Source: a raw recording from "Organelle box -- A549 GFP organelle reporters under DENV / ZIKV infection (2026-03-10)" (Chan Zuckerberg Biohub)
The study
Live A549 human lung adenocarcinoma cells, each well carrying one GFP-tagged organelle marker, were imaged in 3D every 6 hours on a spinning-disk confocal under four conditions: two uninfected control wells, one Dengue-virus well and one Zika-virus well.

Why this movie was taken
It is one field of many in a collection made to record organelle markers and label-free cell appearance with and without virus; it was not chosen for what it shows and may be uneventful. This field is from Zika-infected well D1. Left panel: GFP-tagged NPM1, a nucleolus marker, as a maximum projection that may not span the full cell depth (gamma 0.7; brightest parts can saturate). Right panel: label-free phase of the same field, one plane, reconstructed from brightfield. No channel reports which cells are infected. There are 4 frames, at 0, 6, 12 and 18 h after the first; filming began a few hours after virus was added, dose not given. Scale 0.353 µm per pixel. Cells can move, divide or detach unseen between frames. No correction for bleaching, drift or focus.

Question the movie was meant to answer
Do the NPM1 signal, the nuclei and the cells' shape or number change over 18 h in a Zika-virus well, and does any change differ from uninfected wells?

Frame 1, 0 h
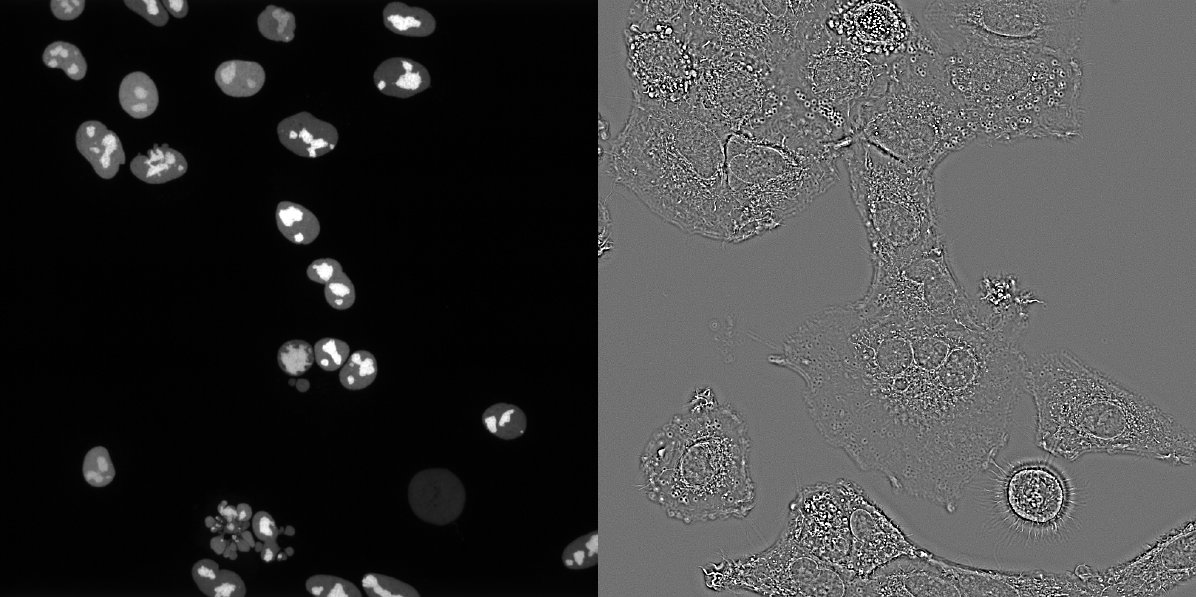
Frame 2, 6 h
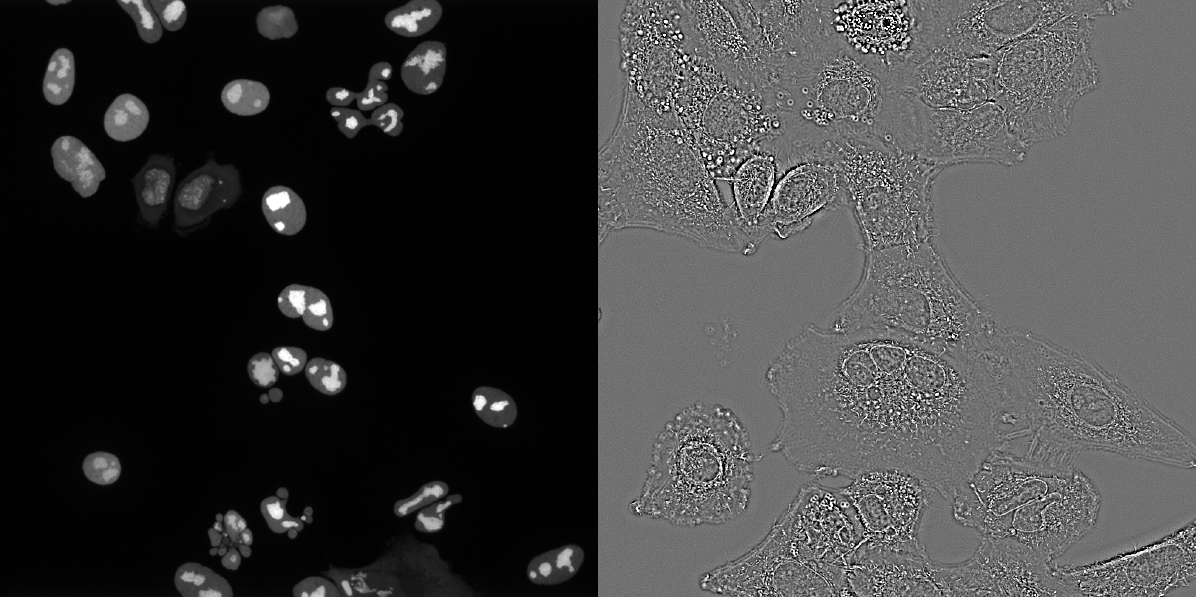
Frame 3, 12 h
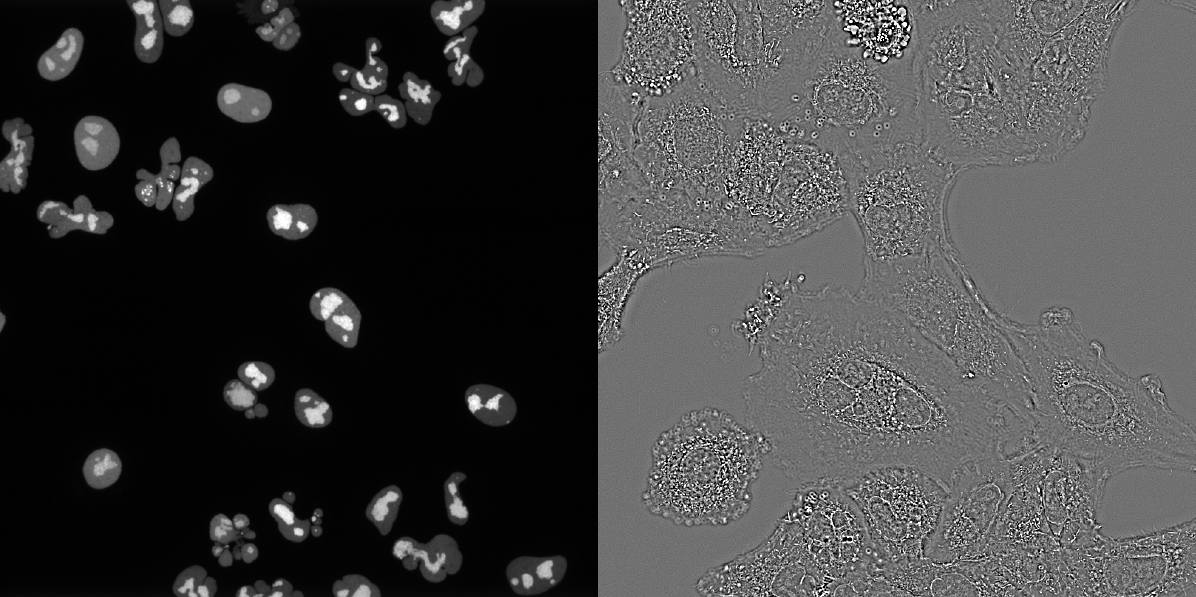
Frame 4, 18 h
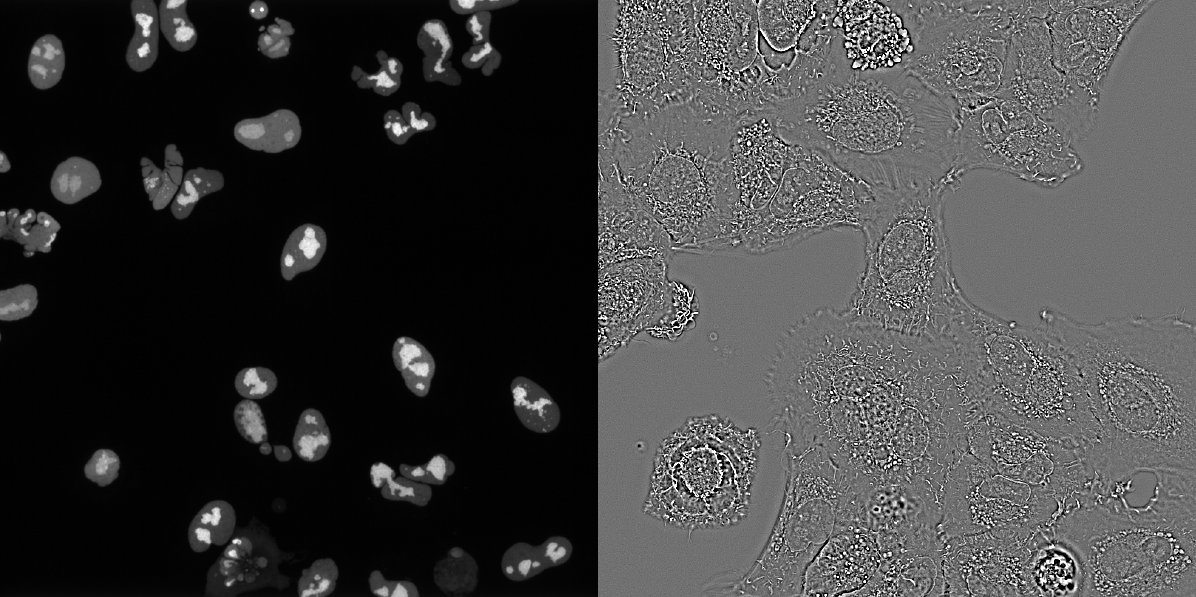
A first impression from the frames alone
Lobed nuclei accumulate in the Zika well, mostly where one nucleus has been replaced by two. Frames: clearly indented or fragmented nuclei go from about 2 of 16 to 7 of 23, 10 of 21 and 9 of 21, while the four control fields stay low (counts from the notes). Several lobed nuclei lie as neighbouring pairs where a single oval nucleus lay 6 h before. Known: Zika is reported to raise mitotic errors in neural progenitors and to rearrange the perinuclear cytoskeleton. Inference: infection may damage mitotic exit, so cells survive with misshapen nuclei and intact nucleoli rather than dying. One Zika well, no infection marker and an already abnormal start limit this.

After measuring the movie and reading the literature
Lobed nuclei increase in one Zika well
Over 18 hours the share of clearly notched or lobed nuclei among separately outlined ones rose from 2 of 33 to 15 of 45 in three fields of one Zika-treated well, and stayed at about 1 in 20 in two control fields; whether the virus causes it is untested.

What cannot be tested comes first. There is one Zika well, no infection marker, no cytoskeleton channel and no mock-inoculum control, so this report establishes a change in nuclear shape, not its cause.

The change is seen. Among nuclei outlined singly, those with solidity below 0.93 rise from 2/33 to 15/45 over 18 h in three Zika fields and stay at 1/20 and 1/24 in two uninfected fields from two wells; the contrast at 18 h holds over four segmentation settings. Scoring by eye from a shuffled gallery, after I had seen the fields, gives strong lobing in 7/46, 10/49, 17/52 and 15/55 Zika nuclei against 1/22, 3/29, 4/36 and 1/30 controls. Leaving out the main field, chosen for this feature, Zika is 4/29 to 8/34. 

Some measurements go the other way. ZIKV_13 shows no net rise in strong lobing (3/12 to 3/13). The Zika strong class is flat from 12 to 18 h. Control un1_2 reaches 4/20 at 12 h before falling to 0/17, while its mild cases rise. The Zika well may have begun more lobed (not significant).

Two parts of the first reading need changing. The change may not be Zika-specific: the single Dengue field goes from 1/10 to 6/19 strong. And division is a common setting but not required: in ZIKV_6 one nucleus with the same two nucleoli and no doubling falls from 0.982 to 0.912. It is one of three undivided nuclei tracked; one changed slightly and one, already lobed, became smoother. In the main field several ovals are replaced by lobed pairs, but one mitosis gave one smooth and one lobed daughter. I cannot show that controls round up faster, because the control tracks are too few and one identity is uncertain.

A virus-linked deformation is the likeliest reading (0.55). The suggested mechanism, perinuclear remodelling, is inferred: Zika gathers cytoskeleton at the nucleus through SUN2 and, in A549, forms one-sided caged replication compartments. Phase shows no clear mass in the notches. Mitotic damage, reported in neural progenitors, may contribute. A well or inoculum effect stays at 0.35.

The data are maximum projections, 3 of 16 Zika, 2 of 32 uninfected and 1 of 8 Dengue fields. Projection tends to hide notches, so it is unlikely to create lobes, but changed nuclear tilt is untested; fields of a well may overlap. The nearest paper opened, PMC13288479, returned no nuclear-shape measurement. What would be new is progressive lobing in live cells, if replicate wells and antigen staining confirm it. Cortese 2017 was not read.

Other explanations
1. Faulty mitotic exit (first reader). For: many main-field cases are fresh pairs; ZIKV causes abnormal mitoses in neural progenitors; ZIKV NS4A interacts with ANKLE2 (abstract), a nuclear-reassembly factor (abstracts). Against: one undivided nucleus became lobed; one main-field mitosis gave a smooth daughter; control daughters can be lobed too; 6 h spacing hides mitosis. As sole cause 0.2, as contributor 0.5.
2. Well, inoculum, density or subclone effect, not virus. For: one Zika well, already 7/46 strong vs 1/22 at the start (p=0.26); no mock-inoculum control. Against: it grows with time and appears in a Dengue field. 0.35.
3. Ordinary A549 irregularity plus division. For: 4/20 strong in un1_2 at 12 h, falling to 0/17. Against: no lasting rise in controls. 0.15.
4. Projection, touching nuclei, saturation, focus. Effect persists in single nuclei at four settings. A maximum projection tends to hide notches rather than make them, but a change in cell thickness or nuclear tilt could alter outlines and was not tested. Two Dengue nuclei are wholly saturated and one Dengue frame is dim. 0.05-0.1.
5. Apoptosis: a few fragmented cells may be dying; most lobed cells stay spread with nucleoli. Minor.

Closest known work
Nearest opened: PMC13288479 (passages): in A549 and neural progenitors, ZIKV and WNV replication vesicles cluster on one side of the nucleus in vimentin and microtubule cages. Same virus and cell line; searches of it for nuclear-shape words returned no nuclear-shape measurement. Left as new: live, progressive nuclear lobing against controls, if virus-linked.
PMC10766649 (opened, passages): ZIKV cytoskeletal rearrangement needs SUN2; no nuclear lobing in the passages.
PMC5180086 (opened, passages): ZIKV-infected neural progenitors show laggards, micronuclei, multipolar spindles, live; other cell type, not interphase lobing.
PMC11796389 (opened, passages returned only references; abstract): ANKLE2 and ZIKV replication.
PMC13517270 (opened, passages): NS3 builds replication-compartment-like structures; no nuclear-shape result returned.
PMC11891074 (review, opened, passages): cites Cortese 2017 on ZIKV cages; that paper was not read.
PMC11835388, PMC11379398, PMC11103583 (abstracts only): Ankle2 defects give abnormal nuclei after mitosis, without virus.

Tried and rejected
Threshold segmentation without removing merged nuclei blurred the contrast: objects below 0.90 at 18 h were 7/18, 4/19 and 1/13 in Zika fields against 1/14 and 2/15 in controls. Merged and mitotic objects were then removed from my gallery list, which depends on my judgement. Search for phase-dense material in the notches: inconclusive. Lineages in clusters: distances of 7-36 px between marker and object in a check mean merged or wrong objects, so these are not used as single-nucleus shapes. The left-edge main nucleus (0.964 to 0.833, near-constant area) was left out because division could not be excluded. Two last searches were refused. Well-level statistics are impossible.

